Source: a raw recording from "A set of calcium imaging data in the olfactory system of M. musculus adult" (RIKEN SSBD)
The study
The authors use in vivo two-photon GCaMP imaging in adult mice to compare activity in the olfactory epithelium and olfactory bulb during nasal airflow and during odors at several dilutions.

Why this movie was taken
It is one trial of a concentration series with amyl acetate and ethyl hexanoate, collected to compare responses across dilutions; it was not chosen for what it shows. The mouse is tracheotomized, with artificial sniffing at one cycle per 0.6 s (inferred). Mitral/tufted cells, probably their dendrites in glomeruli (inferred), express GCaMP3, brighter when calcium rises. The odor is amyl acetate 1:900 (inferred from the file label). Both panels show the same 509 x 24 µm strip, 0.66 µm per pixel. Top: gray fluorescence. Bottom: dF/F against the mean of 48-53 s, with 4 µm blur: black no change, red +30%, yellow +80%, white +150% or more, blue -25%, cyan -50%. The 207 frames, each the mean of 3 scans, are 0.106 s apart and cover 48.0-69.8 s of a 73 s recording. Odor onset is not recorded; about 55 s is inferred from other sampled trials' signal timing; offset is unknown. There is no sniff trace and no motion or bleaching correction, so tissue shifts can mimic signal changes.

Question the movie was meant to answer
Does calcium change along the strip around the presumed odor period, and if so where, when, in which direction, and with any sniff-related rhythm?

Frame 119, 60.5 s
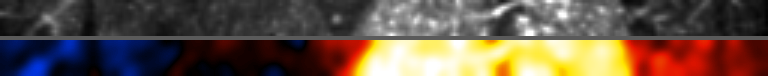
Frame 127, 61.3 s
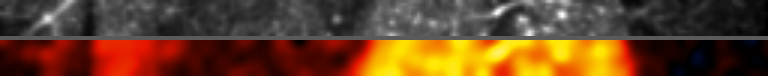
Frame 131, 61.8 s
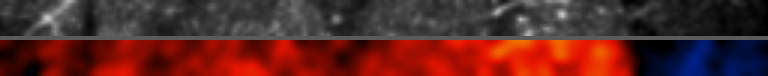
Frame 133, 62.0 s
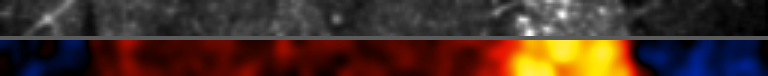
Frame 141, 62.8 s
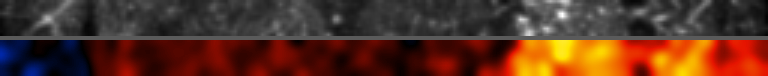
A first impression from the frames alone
The end glomerulus fades during the odor, skips about two sniffs, then responds more strongly after the odor than late in it. Seen: sniff peaks in the end stretch fall from about 143% to 27% above average by 60.4 s. The stretch is near baseline at 61.3 s and about 6-7% below it by 61.8-62.1 s, while the original dendrite's side pulses at 61.1 and 61.8 s. It then pulses at 50-60% at 62.9, 63.5 and 64.1 s, about twice its last odor peaks, and wanes to 15-21% by 68-69.5 s. Adaptation followed by plain washout would predict a steady fall. Inference: the receptor input may have been driven into desensitization, axonal conduction failure or presynaptic inhibition at full odor and become effective again as concentration fell. Alternatively, inhibition peaked late and lifted about 1 s after offset. The pause argues against a merely slow decay. Odor offset is inferred, so the label 'after the odor' is uncertain.

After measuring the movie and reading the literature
Fading glomerulus pauses, then fires again after odor
In one mouse, a smell-processing unit of the brain faded during a six-second odor, missed one sniff just after the odor probably ended, and then pulsed with each sniff for several seconds, in all four trials with different labelled dilutions of one odor; the cause is untested.

What could not be tested comes first: there is no odor or airflow trace, no air-only trial, no sensory axon imaging and no repeat at any dose. File order suggests doses were run from strong to weak. The cause is therefore inferred.

What is seen: the glomerulus at the strip's end responds to amyl acetate, fades, misses a sniff and responds again, in 4 of 4 dilutions in one mouse. At 1:900 its sniff peaks fall from 430% to 70% (gray panel; about 2.7 times the colour-scale values). The sniff due at 61.7 s gives no rise, against a baseline minimum of 16%; the next gives 66%, followed by peaks of 136-161%, about 2.3 times the last odor peaks, waning over seconds. The first reader's two skipped sniffs are really one. In all four trials the missed sniff has zero rise and the next sniff recovers (45, 66, 54, 25%). Lateral motion is negligible, the neighbour is silent during two rebounds, and averaging three scans cannot hide a 0.6 s cycle. Depth was checked only by proxy.

The interpretation is less secure. Desensitization that deepens with dose predicts deeper fading and later recovery at strong doses. Last odor peaks are instead 18, 16, 11 and 11% of the first from 1:100 to 1:8100, and recovery comes at the same sniff. I earlier read recovery as earliest at high dose; per-sniff analysis does not support that. The adjacent glomerulus stays active after 1:100, for about four seconds after 1:900, and not after the weaker doses, so effective dose, or trial order, did change. Yet absolute first peaks in the end glomerulus barely differ (0.346-0.365), as saturation would give. Adaptation saturated at every dose therefore remains a near-equal rival (40%).

I slightly favour the reader's alternative, suppression outlasting the odor and then lifting (45%). The basal sniff pulse disappears in the gap, and fluorescence falls below baseline, though locally by only 0.9-3.4 SD. With ethyl hexanoate, in one trial, this glomerulus jumps to 132% at presumed offset after a weak response. A second odor pulse (8%) is argued against by silence elsewhere in the strip.

The probable source paper could not be read. The nearest opened paper, PMC13066794, reports seconds-long OFF activity in mouse glomeruli at fixed concentrations and lists concentration scaling as untested. PMC8059884 finds adaptation and suppression already in glutamate input, which speaks against a purely bulbar origin. What remains is a new case of a known kind: one ON-excited glomerulus repeating fade, missed sniff and rebound across four labelled dilutions. Imaging axon calcium with an odor detector, in randomized dose order, would separate the accounts.

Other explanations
1. Receptor or axon adaptation saturated at all doses, with undershoot and recovery on residual odor: about 40%. For: near-identical first peaks, lingering activity in neighbours. Against: an 80-fold labelled change in residual odor should change the recovery, yet it starts at the same sniff in 4 of 4; rebound is 141, 161, 151, 107%. A very high-affinity glomerulus is not excluded.

2. Lateral inhibition released by a neighbour switching off, as sole cause: about 5%. For: the x 375-495 stretch falls below half at 61.44-61.55 s in all four, before recovery. Against: the adjacent glomerulus is active during the rebound at 1:100 and 1:900 and silent at 1:2700 and 1:8100, with rebound in all. Unseen neighbours were not tested.

3. A second odor pulse or valve event near 62 s: about 8%. For: fixed timing in 4 of 4; no odor trace. Against: no matching jump elsewhere in the strip; none in the adjacent glomerulus at 1:2700 or 1:8100; ethyl hexanoate declines through it.

4. Motion, bleaching, saturation, bleed or display: about 2%. Against: checks. Averaging 3 scans (0.106 s) cannot remove a 0.6 s cycle or create sniff pulses. Black-level subtraction inflates percentages, not order or sign. The excerpt (48.0-69.8 of 73 s) omits the final 3 s only.

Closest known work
Nearest: PMC13066794 (passages opened; found): mouse bulb dendrite glomerular imaging plus locust; seconds-long OFF responses anticorrelated with ON responses, including suppression after offset and rebound excitation after suppression during odor. Same: long OFF activity in mouse glomeruli. Differs: fixed concentrations (concentration scaling listed as untested). Left as new: one ON-excited glomerulus that fades, misses one sniff and is re-excited sniff by sniff in 4 of 4 dilutions.

PMC8059884 (passages opened): glutamate input to mitral/tufted dendrites adapts, facilitates or is suppressed over inhalations, adaptation tending to grow with concentration; suppressive calcium usually accompanies suppressed glutamate. Favours an input-level origin, against my preferred circuit reading. No missed-sniff-and-rebound in the passages read.

PMC3578271 (passages opened): juxtaglomerular cells with OFF responses timed to offset of isoamyl acetate; 2% of responding glomerular regions were OFF. Differs: ON-fade-OFF in one glomerulus not described in the passages read.

PMC4585128 (passages opened): habituation after 30 s odor is peripheral and lasts minutes; does not explain recovery within about a second.

PMC11908152 (passages opened): non-monotonic concentration responses from inhibition; no match for offset or rebound.

PMC5890244 and PMC5517565 (opened): nothing matching. Patterson et al. 2013, cited in a check, was not returned by a check and not opened.

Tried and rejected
Earlier reading that recovery is earliest at high dose: withdrawn after per-sniff analysis, since all four trials resume at the same sniff. Switch to different dendrites: rebound map correlates with early-odor map at 0.84 in the main movie and 0.71-0.84 across four; weights differ somewhat, not enough to claim different cells. Sniff-phase shift between odor and rebound: small, 0.98 to 0.89 cycle at 1:100 and 0.35 to 0.30 at 1:900; not pursued. Bleed from the adjacent glomerulus rejected. Neighbour release as sole cause disfavoured.

